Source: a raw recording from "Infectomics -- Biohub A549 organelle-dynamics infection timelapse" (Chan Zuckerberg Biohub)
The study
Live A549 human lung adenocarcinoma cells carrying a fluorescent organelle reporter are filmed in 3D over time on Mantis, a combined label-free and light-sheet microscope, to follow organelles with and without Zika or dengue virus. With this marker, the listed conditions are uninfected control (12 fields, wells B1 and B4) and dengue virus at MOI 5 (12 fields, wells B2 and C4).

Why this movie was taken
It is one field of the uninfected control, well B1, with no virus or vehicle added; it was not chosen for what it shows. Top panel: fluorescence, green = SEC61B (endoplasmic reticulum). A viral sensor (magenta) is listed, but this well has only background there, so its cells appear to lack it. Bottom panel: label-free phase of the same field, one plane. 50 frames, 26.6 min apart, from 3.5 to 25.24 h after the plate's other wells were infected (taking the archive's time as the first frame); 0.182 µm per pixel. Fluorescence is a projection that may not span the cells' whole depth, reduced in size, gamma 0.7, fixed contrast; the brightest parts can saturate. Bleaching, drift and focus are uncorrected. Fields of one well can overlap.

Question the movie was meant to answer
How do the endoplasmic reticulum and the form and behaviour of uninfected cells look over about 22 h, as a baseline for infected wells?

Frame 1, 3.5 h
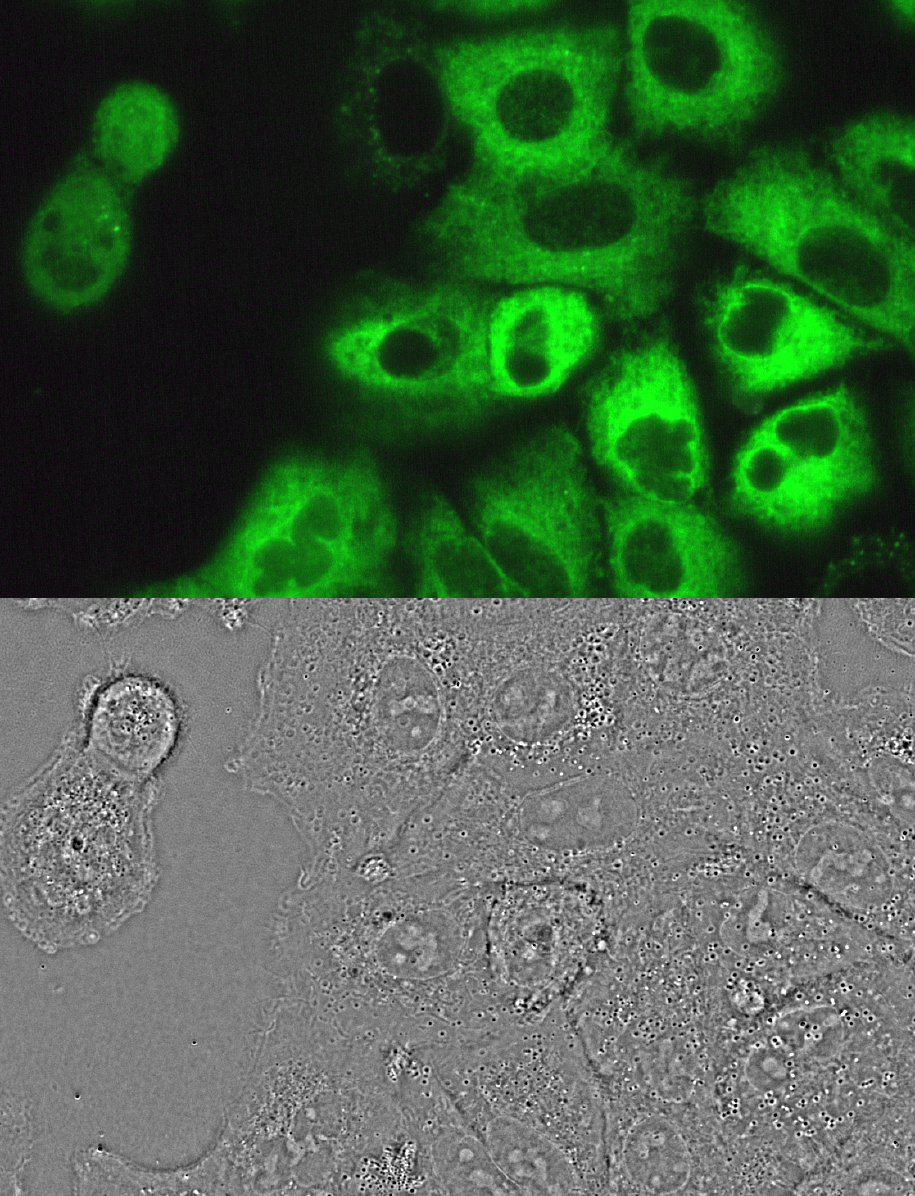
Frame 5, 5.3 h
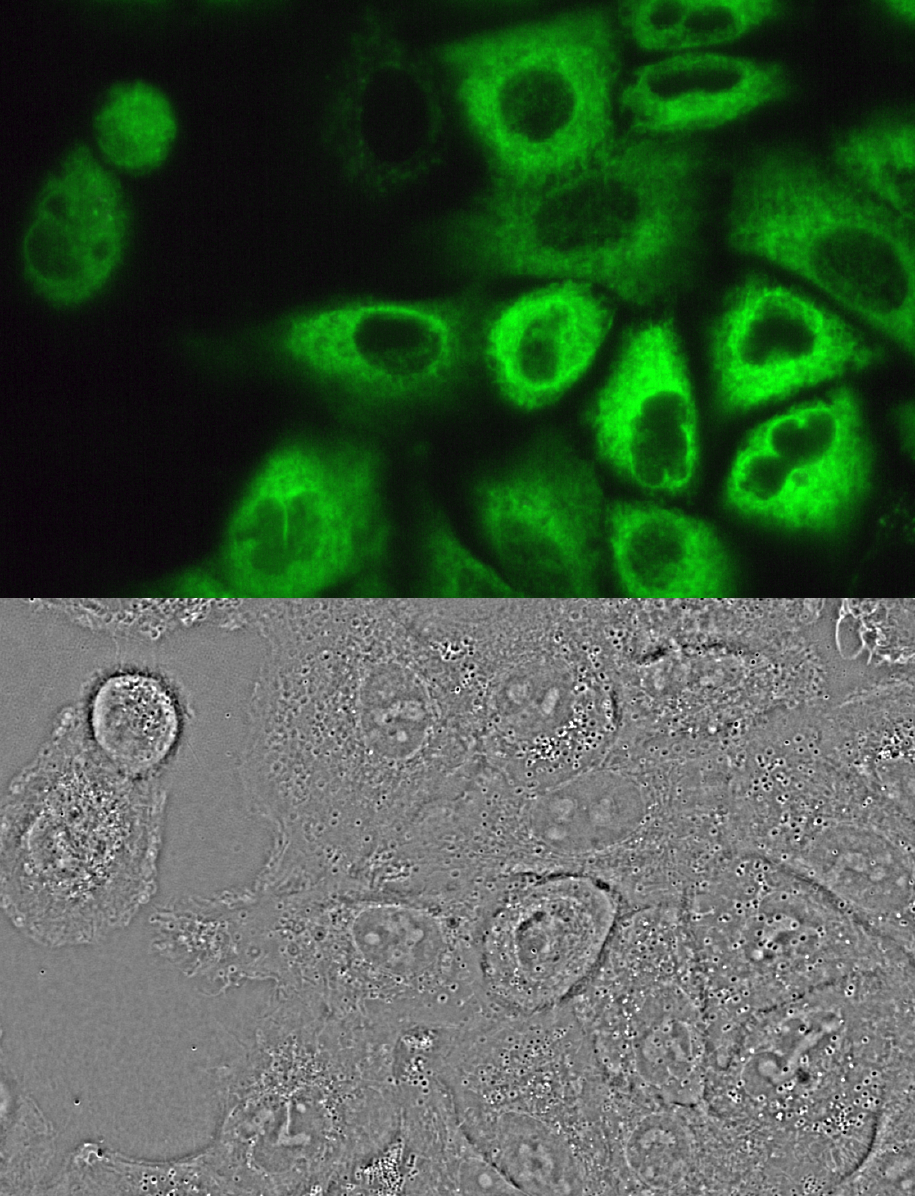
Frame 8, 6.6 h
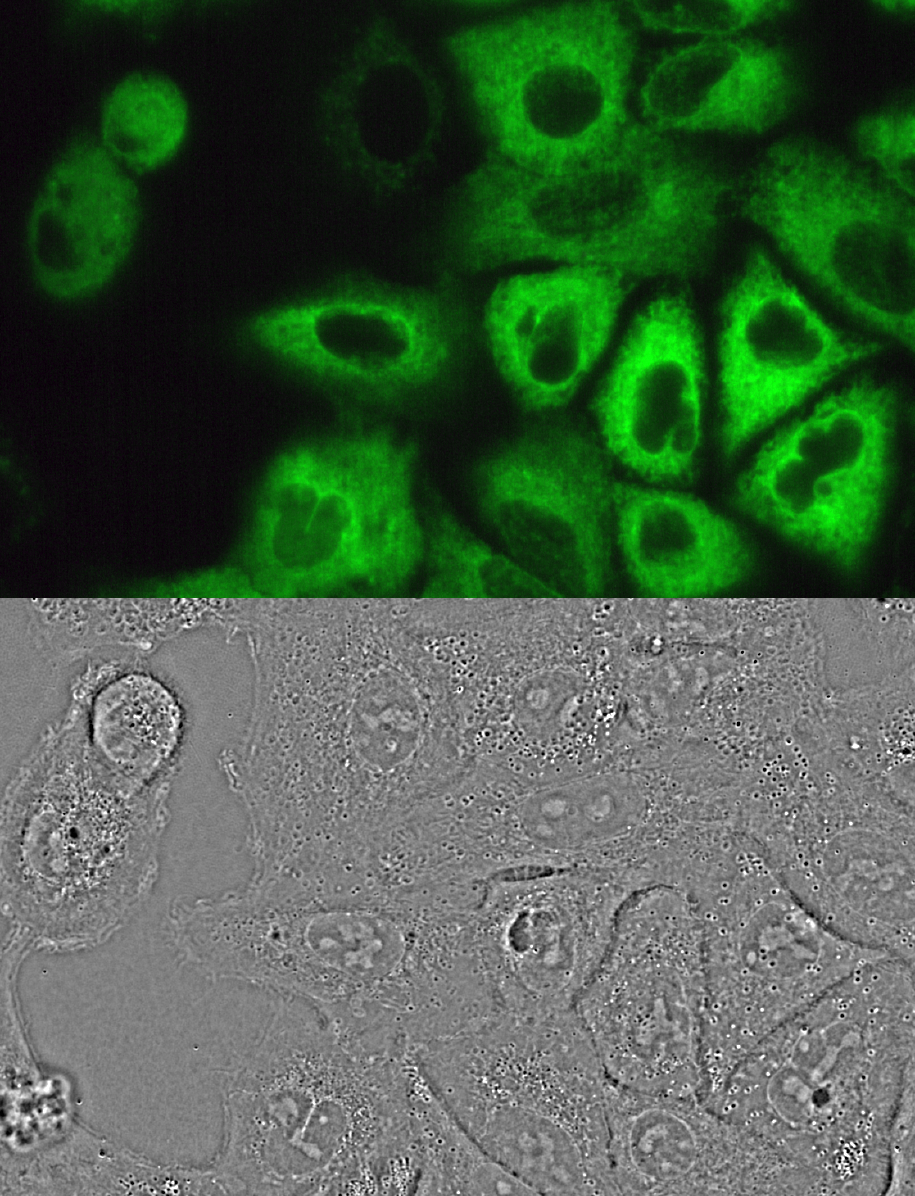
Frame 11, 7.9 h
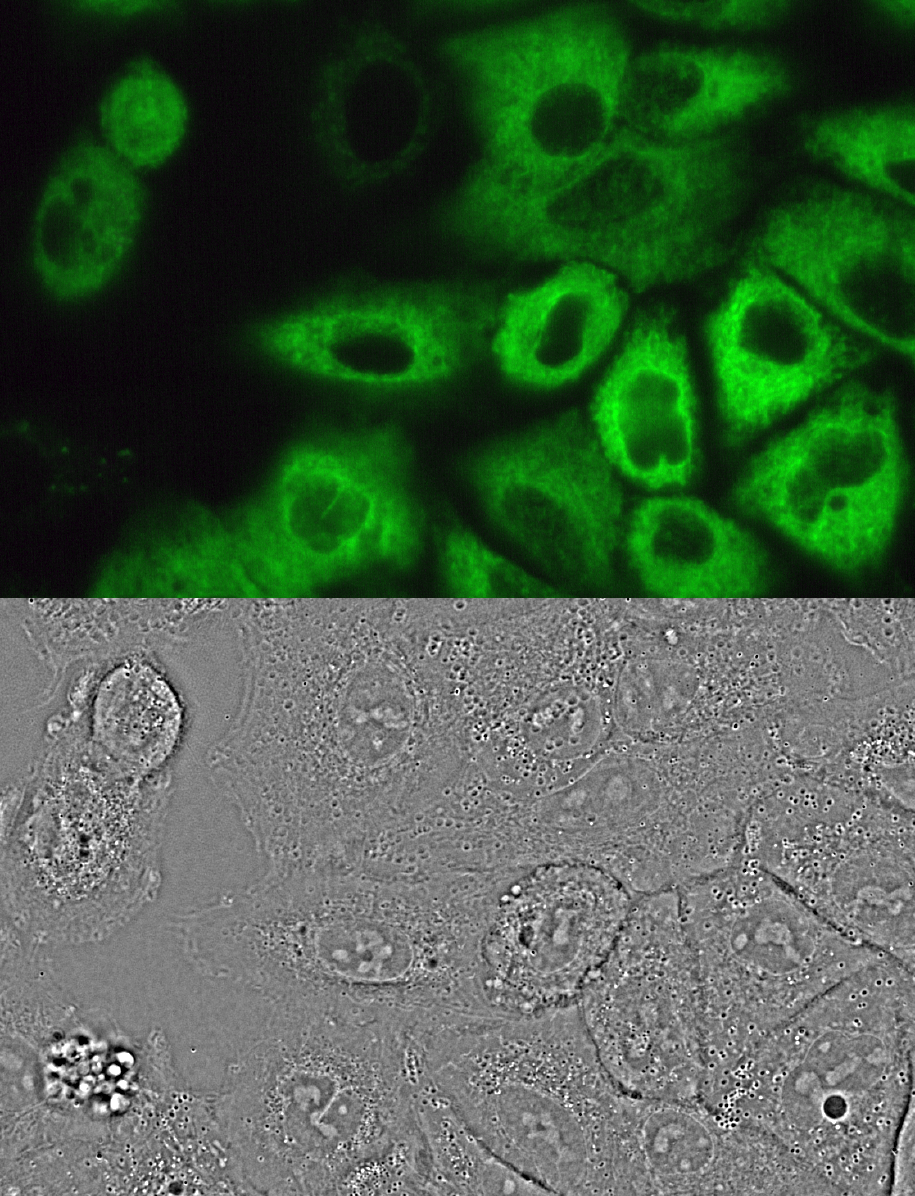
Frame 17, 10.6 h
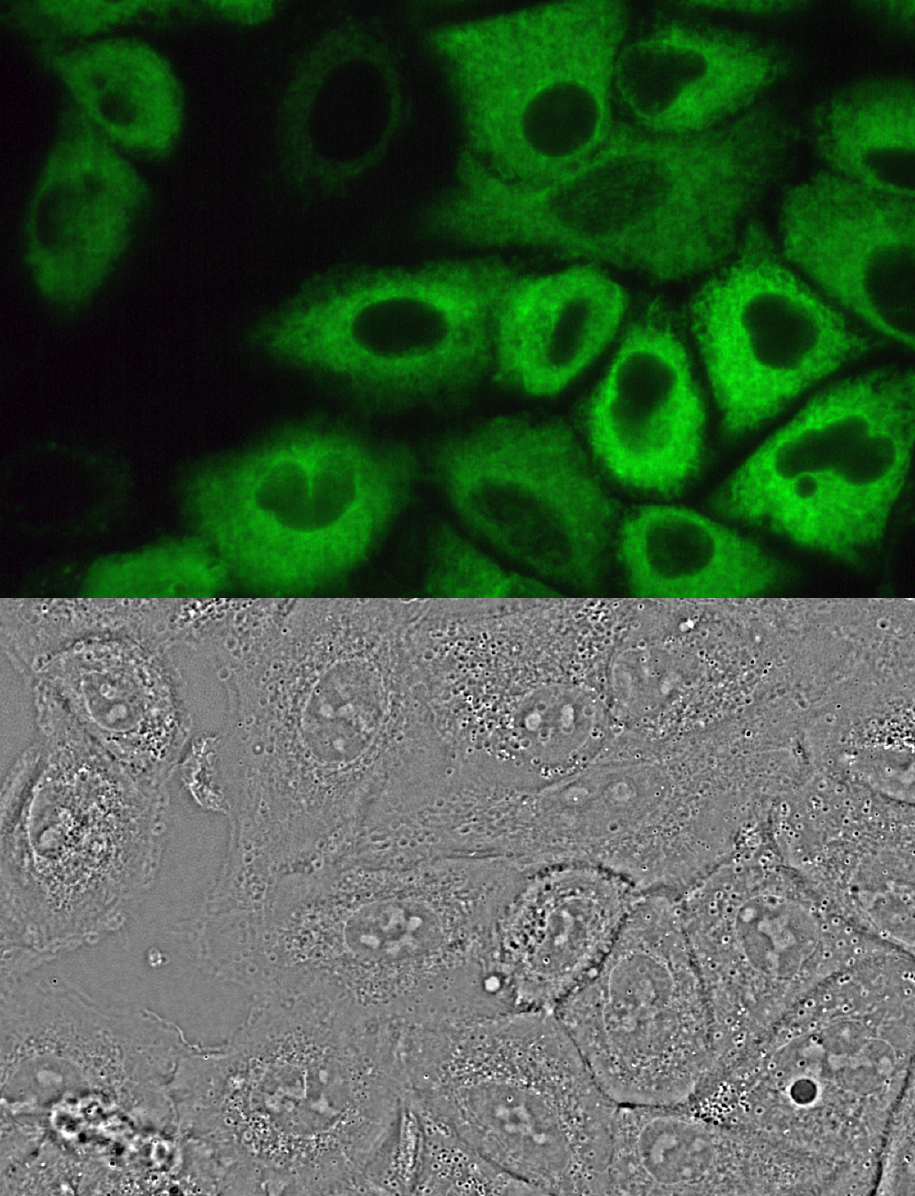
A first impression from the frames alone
Nuclei that are spurred and lobed at the start smooth out over hours before mitosis, so lobing may mark time since the last division. At 3.5-4.4 h the triangular cell has a heart-shaped nucleus with SEC61B-positive spurs. It is oval by about 8.4 h, large and smooth at 14.6-18.1 h, then divides. The neighbour loses its spurs and small side pouch between 7.9 and 9.7 h, keeps a kidney-shaped nucleus, and divides at 21.7-22.1 h. Daughters born at 17-22 h show the same spurs, crescents and partitions, and some of these are relaxing by 25.2 h. The irregular nuclei at the start may therefore belong to recently born cells rather than being a fixed cancer-cell trait. The sphere-bearing cell is a counterexample, because it keeps a lobed nucleus until it divides. If the idea holds, nuclear shape in infected wells must be compared at matched cell-cycle age.

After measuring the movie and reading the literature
Some lobed cancer-cell nuclei smooth before division
In uninfected lung cancer cells, some creased or lobed nuclei slowly grow and round out before the cell divides, but only three of six newborn nuclei measured were clearly lobed and other nuclei stayed kidney-shaped all day, so shape does not tell a cell's age.

The test this idea needs, nuclear shape against known time since division in many unselected cells, was not done. What could be measured, six daughters of four divisions, does not establish it: three of six were clearly lobed at first, and two of six securely became smoother with age. One did not rise significantly, two trended slightly down, and one could not be identified with confidence when it smoothed.

The reader's observation itself stands, in both named cells. In the triangular cell, ER-lined spurs indent the nucleus at 3.5-5 h; it is smooth by about 9 h, grows, and divides at 19.0-19.5 h. Solidity rises from 0.895 to 0.979 while its section grows from 84 to 146 µm². The neighbour loses its spurs by 8-9 h, keeps a kidney shape and rounds at 21.7 h. By eye, five of six daughters of the three divisions here begin crescent, lobed or partitioned. So lobing was not fixed in these cells. That their early lobing followed a recent birth is untested: those births were not filmed.

Another field of the same well offers four daughters. One became deeply lobed within 1-3 h and smooth by about 6-8 h. Its sister stayed lobed to at least 10.6 h. The other pair was only briefly or slightly indented. In the other control well, two kidney-shaped nuclei became less concave but stayed kidney-shaped for 21-22 h, one until it rounded for mitosis. A partitioned nucleus elsewhere lasted over 15 h. Lobing is therefore neither present in every newborn nor confined to them, and cannot serve as an age mark here.

Growth and spreading may explain the smoothing, but neither cause was tested. The nearest paper opened, PMC10308086, says excess lamina is folded in rounded cells and drawn smooth as they spread. What remains new is a handful of tracked A549 examples and their variability.

Could the imaging have produced it? The images are projections that may miss part of the cell's depth, and focus shifts change outlines between frames. Solidity tracks image contrast, up to rho 0.81, so slow, small rises could be partly optical. A nucleus turning or flattening could also hide a fold. The resolved spurs and partitions, followed over many frames, are unlikely to be artefacts. Comparing infected and control nuclei at matched division age is a sensible precaution, but no infected movie was examined.

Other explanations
1. Persistent cell-specific lobing (ploidy, mis-segregation, vimentin or microtubule indentation, lamin state). For: two kidney nuclei over 21-22 h; a partitioned nucleus in B_1_000000 from frame 1 to at least 36; one daughter lobed at least 10.6 h. Against as sole cause: the triangular cell, neighbour and one daughter clearly reverse. About 60% that it contributes.
2. Cell compactness or spreading rather than age. For: lobing was seen in compact cells; published model. Cell height and spread area were not measured. About 60% as proximate cause, overlapping with the main account.
3. Common recovery from handling or plating, since several cells are lobed at frame 1 and improve together. Against, weakly: at the same clock time (frames 39-50) one younger daughter is 0.893 against 0.974 for two older ones; but the other younger daughter (0.955) nearly equals a third older track (0.959, uncertain identity), and these are different fields. About 25%.
4. Projection, focus or segmentation: see full report. About 15% as sole cause for the named cells, more for small solidity differences.
5. Regression to the mean: the mother cells were picked partly because they looked lobed. Daughters were picked by division, and half of them were not lobed. Real for the mother set.

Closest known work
Nearest: PMC10308086 (opened, passages): the lamina's excess area is folded in rounded cells and smoothed as cells spread. Same direction, and a mechanism; passages concern fibroblasts and a model, not daughters tracked in A549, and call nuclei 'rounded' just after mitosis. Left as new: only tracked A549 examples and their variability.
PMC6726894 (opened, passages): HeLa FUCCI, MEF and MRC5; nuclei flatten during G1 before S phase. Shape tied to cell-cycle stage; height, not lobing.
PMC13650492 (opened, passages): nuclear wrinkles in MCF10A rise with density and rounding and are reversible at low density. Same kind of fold; cause is geometry, not age.
PMC13761373 (opened, passages): in MEFs, blebs form mostly within 12 h of mitotic exit and many persist to the next mitosis. Early timing shared; blebs arise from normally shaped nuclei and are not folds that relax.
PMC11647624 (opened by keyword only, a check, no useful passage; abstract): vimentin at concavities of lobed cancer nuclei; a rival for persistent kidney shapes.
PMC12669695 (abstract only): without Aurora A activity, chromosome sets bend around spindle poles at mitotic exit; a lead for crescent nuclei.

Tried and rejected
Two segmentation schemes leaked into background or cut nuclei and were not used. The sphere-bearing mother's nucleus could not be outlined reliably and is described by eye. Bleaching alone was rejected because a late daughter is still outlined as concave (0.90) in the dimmest frames. Partial correlation of solidity with frame, controlling for area, ran from -0.43 to 0.76 and was negative in 3 of 15 tracks: no claim that age acts apart from nuclear size. A two-fold difference in smoothing time between sisters was dropped, because the slower sister's identity is uncertain when it smooths. Searches found no paper tracking lobing against time since division in A549.

